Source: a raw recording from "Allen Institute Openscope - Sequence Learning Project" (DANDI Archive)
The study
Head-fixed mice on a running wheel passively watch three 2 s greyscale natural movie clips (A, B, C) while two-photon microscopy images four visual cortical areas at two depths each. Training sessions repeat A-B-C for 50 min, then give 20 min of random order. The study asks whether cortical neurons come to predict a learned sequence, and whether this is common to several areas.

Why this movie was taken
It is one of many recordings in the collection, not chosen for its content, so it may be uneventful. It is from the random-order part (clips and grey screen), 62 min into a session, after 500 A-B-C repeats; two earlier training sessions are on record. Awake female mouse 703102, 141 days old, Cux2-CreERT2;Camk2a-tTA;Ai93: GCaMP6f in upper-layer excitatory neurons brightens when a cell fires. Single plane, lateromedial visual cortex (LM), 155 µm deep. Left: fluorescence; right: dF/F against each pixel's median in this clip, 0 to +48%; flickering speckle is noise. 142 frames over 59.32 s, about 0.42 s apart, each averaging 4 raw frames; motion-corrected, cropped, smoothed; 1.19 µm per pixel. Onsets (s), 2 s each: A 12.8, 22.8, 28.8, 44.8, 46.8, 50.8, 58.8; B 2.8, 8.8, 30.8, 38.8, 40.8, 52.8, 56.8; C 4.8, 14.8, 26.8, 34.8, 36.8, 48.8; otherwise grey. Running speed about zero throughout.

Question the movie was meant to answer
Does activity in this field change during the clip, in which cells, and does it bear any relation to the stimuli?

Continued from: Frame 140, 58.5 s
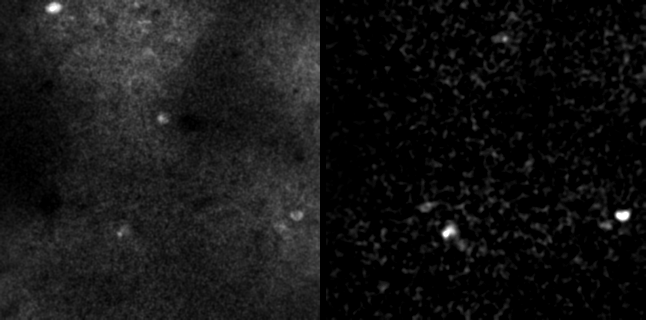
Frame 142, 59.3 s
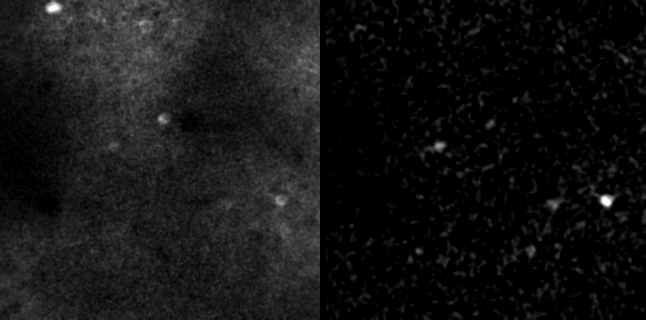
LM closes its last clip B and turns over to cells of clip A within 0.5 s of the switch. The ringed newcomer beside the edge neuron, at the dF/F ceiling at 58.5 s, is nearly gone by 58.9 s, so it probably fired only a short burst. The distant late-B soma lingers moderately at 58.9 s and then clears. A lower soma is active at 58.9 s, only 0.1 s into A, and nearly gone by 59.3 s. It is the cell that fired at the end of all six earlier B's, so this is late-B spiking rather than drive from A: seven of seven, whether C, B, A or grey followed.

At 59.3 s, 0.5 s into A, an edge soma near the newcomer saturates dF/F, with a ring in raw fluorescence; it has also fired 0.2–0.5 s into several earlier A's. The A neuron is rising weakly at its usual place, so it responds in all seven A's.

Across the clip, activity is sparse but substantially stimulus-locked: the strong C neuron, the A neuron and the mid-B and end-of-B neurons repeat at fixed moments after differing predecessors. This favours clip content over learned order, but does not rule out a smaller influence of prediction.

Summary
Upper layer 2/3 excitatory neurons of LM fired sparsely and briefly: most somata stayed quiet while small sets fired in turn, and those sets largely repeated with the clip. In C, a central soma came first (0.2–0.6 s in, clear in five of six). A strong neuron between the two persistently bright bodies followed, starting about 0.5–0.9 s in, in all six C's (5.9, 16.0, 27.8, 35.8, 37.9, 49.6 s), with a weaker upper soma beside it. In A, one soma fired 0.5–0.9 s in, in all seven (13.5, 23.6, 29.4, 45.4, 47.5, 51.7, 59.3 s). In B, an edge neuron opened five of seven, another soma followed at 1.1–1.5 s (clear in six, marginal in the last), and a third fired about 2 s after onset in all seven. Grey did not silence the circuit: one bright edge neuron was active for seconds (from 19.4 s, fading by 24 s) and a corner neuron fired at 44.6 and 56.0–56.8 s. Running cannot explain this, since the mouse stayed still.

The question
The movie answers it largely. Activity changes in scattered somata, and several are locked to one moment of one clip, far more than when clip labels are shuffled. The cells were picked from the same movie, but in two other recordings of this field the strong C, A, mid-B and end-of-B neurons again preferred the same clips and moments, during running with random order and at rest with fixed order. The C neuron fired after B, A, grey and C, so learned order is not required. Its one burst after B was of ordinary size, and the A neuron was weakest after C at 29.4 s but not at 51.7 s. So few learned transitions cannot show whether order scales responses; prediction remains untested.

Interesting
1. Two neighbouring mid-B somata, about 23 µm apart, fired together at 32.0, 40.0 and 53.9 s, yet one responded in nearly every B and the other clearly in only those three. They may share input but differ in threshold or inhibition. I am sure of position and timing, not of cause. Comparing their trial-to-trial correlations over the full session, with neuropil subtraction, would test this.

2. The bright edge neuron's seconds-long event under grey, with a nearby thin process also brightening, suggests sustained bursting or poor calcium clearance in an overloaded cell. I am sure of the event, unsure of the cause. Brief epileptiform events, usually covering large cortical regions, were seen in one of seven mice of this genotype elsewhere (PMC5604087), but this slow single-cell event does not resemble them. Nuclear indicator filling and full-session event durations would help; an unhealthy cell should be excluded.

3. The diffuse signal follows each clip: high in early B, briefly raised in C, low in A. Averaged over clips, the change is as large in the dark vessel shadow as in tissue nearly twice as bright, and similar in size in the other two recordings of this field, so most is probably screen light reaching the detector. Rises under grey (as at 26.1 s) do grow with tissue brightness, so those may be neuropil or axial motion. A recording with the laser off would settle this; local background subtraction is needed before any neuropil claim.

